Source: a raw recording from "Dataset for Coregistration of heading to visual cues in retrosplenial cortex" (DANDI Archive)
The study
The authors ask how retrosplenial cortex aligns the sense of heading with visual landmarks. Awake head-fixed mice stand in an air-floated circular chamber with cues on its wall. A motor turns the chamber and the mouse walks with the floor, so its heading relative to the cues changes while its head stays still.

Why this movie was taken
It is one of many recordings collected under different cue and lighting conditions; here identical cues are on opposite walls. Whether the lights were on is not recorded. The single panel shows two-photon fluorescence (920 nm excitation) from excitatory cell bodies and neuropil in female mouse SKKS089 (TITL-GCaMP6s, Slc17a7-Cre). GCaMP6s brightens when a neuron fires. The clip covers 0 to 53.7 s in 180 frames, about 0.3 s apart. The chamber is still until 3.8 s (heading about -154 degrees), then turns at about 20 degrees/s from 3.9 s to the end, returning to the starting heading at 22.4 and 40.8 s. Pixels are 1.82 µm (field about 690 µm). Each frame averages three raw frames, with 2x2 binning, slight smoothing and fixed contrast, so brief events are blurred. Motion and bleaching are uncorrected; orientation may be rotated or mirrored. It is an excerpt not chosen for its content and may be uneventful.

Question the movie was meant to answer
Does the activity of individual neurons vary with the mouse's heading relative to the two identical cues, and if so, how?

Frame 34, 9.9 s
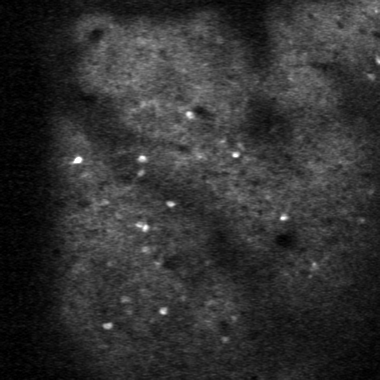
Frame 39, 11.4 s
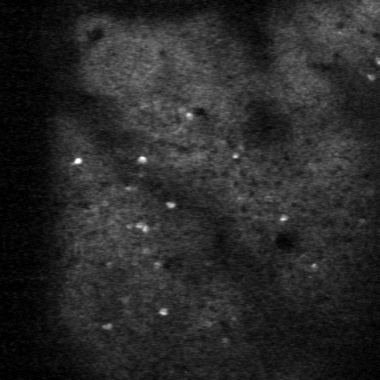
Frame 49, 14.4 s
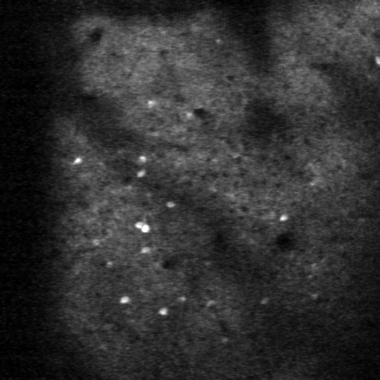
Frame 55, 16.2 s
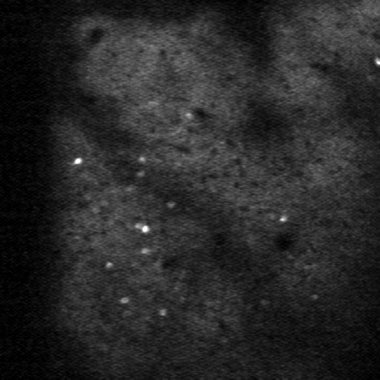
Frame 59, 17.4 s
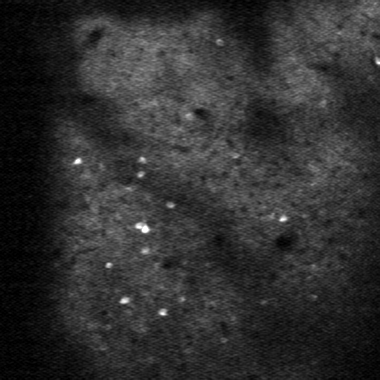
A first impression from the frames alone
Recruitment episodes may keep a similar rhythm each turn although the recruited cells change. Frames and notes: joint brightenings fall at about 9.9, 14.4-14.7, 17.4 and 21-22.2 s in turn one, 27.6-27.9, 33.6, 35.7 and 40.5 s in turn two, and 46.2, 51.3 and 53.1 s in turn three. The intervals run long, short, medium, long; then long, short, medium, long; then long, short. Most episodes lie within about 0.6 s of one turn (about 18.4 s) after a predecessor; 53.1 s is about a second early. Membership differs: for example, the neuron above and left of the left-of-centre pair dominates at 53.1 s but not at 17.4 s. Inference: something locked to rotation (cue view, gait adjustment, arousal, chamber wobble) may gate the whole population while slower factors choose the cells. Single-cell tuning tests would miss this. Caution: I picked the episodes by eye, they are frequent enough for chance matches, neuropil does not repeat reliably, and the 51.9 s decline sits at the 33.6 s heading.

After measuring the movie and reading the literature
Brightening episodes do not keep time with turns
Many neurons in this mouse's cortex brighten together every two seconds or so, but when all 24 such moments are counted blindly they repeat from one chamber turn to the next no more often than chance; only a hand-picked 11 seemed to.

Untested first: running, pupil, axial position, lighting and more turns are unavailable, so the cause of these brightenings cannot be shown.

Retrosplenial tissue in this clip does brighten jointly. All 11 episodes named by the first reader fall near peaks in whole-field brightness, neuropil and the mean of 258 registered, neuropil-subtracted regions. Different cells stand out: the one picked out at 53.1 s is near its median at 17.4 s.

The claim that these moments recur at the same point of each turn fails blind measurement. There are 24 events after rotation starts, one every 2.0 s; 13 were not listed, including the largest. Of 16 that could have a partner one turn earlier, 10 do, with 10.3 expected. Taking only the 11 largest gives 3 of 8, also chance. Phase is flat for one-fold and two-fold symmetry, and the population trace does not correlate with itself one turn later.

Against this reading, the reader's own list does look locked: 6 of 7 within 0.75 s, p=0.0025, and a random 11 of 24 events would almost never do so (0.1%). Yet a deliberate search finds an equally good subset in 39 of 100 trains with shuffled intervals. Since the list was chosen by eye while the rhythm was being sought, its p value cannot be taken at face value. I infer selection. The clip being short, frame averaging and sparse stills all make this easier.

Sensitivity is limited: injected locking was found reliably when strong and precise, about one time in five at 40% of variance. None of five other movies shows consistent locking; one from the same mouse gives isolated positives that other thresholds and measures do not support.

What accompanies the episodes is image movement: 19 of 24 events here follow or coincide with large frame-to-frame displacement (9.5 expected, p=0.006), as in three other movies; two movies do not reach significance by this count. Vessels and the dark edge brighten too, and only 3 of 24 events last 0.9 s or more to half height, suggesting an optical part. The cell-to-neuropil ratio rises slightly, but only 48-65% of regions go up per event, so recruitment is partial. Brief movement or arousal is the likeliest source, inferred only. Displacement itself does not repeat per turn.

The source passages read do not report such episodes. The nearest opened paper, PMC7438634, already shows locomotion-modulated retrosplenial neurons; PMC10238096 and PMC7318612 cover brief-movement signals and axial artefacts. Nothing new remains.

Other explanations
1. Rotation gates the population at fixed headings (reader's inference). For: reader's list, 6 of 7, p=0.0025. Against: 10 of 16 versus 10.3 expected on blind events; 3 of 8 for the 11 largest; 0 of 5 other movies consistent. About 0.05.
2. Two-fold locking to the identical cues. Against: second-harmonic p=0.67-0.90 here, 0.42-0.94 elsewhere; lag-180° r -0.06. About 0.03.
3. Purely optical flicker (axial motion, scatter). For: vessels and edge brighten almost in proportion; short events. Against: cell/neuropil ratio rises; different cells dominate different events. About 0.2 as the account of the brightenings.
4. Weak or loosely timed heading-linked modulation. For: 2.7 turns, power about 20% at 40% of variance; isolated hits in rec_16005542. Not excluded; about 0.1.
5. Membership set by turn. Against: 7 one-turn pairs share membership no more than other pairs 14-24 s apart (r -0.04 versus -0.05).

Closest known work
Nearest opened: PMC7438634 (passages): two-photon imaging of mouse retrosplenial neurons; locomotion modulates many, more than in V1. Same area and method; differs in measuring run speed, gratings/darkness, no chamber rotation. After it, nothing is left as new here.
PMC10238096 (opened in passages): brief whisker twitches and movement bouts with fast rises in cholinergic/noradrenergic axons across dorsal cortex including putative retrosplenial, and an imaging artefact in correlations at movement onset; differs: neuromodulatory axons.
PMC7318612 (opened in passages): axial shifts during movement change brightness; differs: V1 synapses.
PMC8823706 (not opened, abstract): angular head velocity in retrosplenial cortex, mainly vestibular; head rotation rather than chamber rotation.
PMC10082791 (source, opened in passages): heading tuning by cell, no population-event timing.

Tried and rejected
Autocorrelation of pooled, neuropil and rise traces, raw and displacement-regressed, against surrogates and circular shifts: null here. Event matching at two prominences and phase tests: null. Largest-event subsets: null here. Cell/neuropil ratio at 360°: r -0.01, rank 42/70; brightest 40, r 0.04, rank 23/70. Displacement itself repeating per turn: r -0.16 at 360°, rank 87/90, not turn-locked. Single-cell heading reliability as a biological positive control was weak here (mean r 0.022 at 360°), so the method is validated only by synthetic injection. The argument that an eye always has six pairs to choose from (99.9%) was too weak alone; the subset search (39 of 100) replaces it. Turn-onset peak near 4.5 s not pursued. No spliced frames noticed; saturation 0.02%. Cannot be run: more turns, lights on/off and rotation-speed comparison, running/pupil regression. Excerpting to 2.7 turns, averaging three frames (brief events blurred and shifted by up to about 0.3 s) and choosing sparse still frames could all help make a false rhythm.

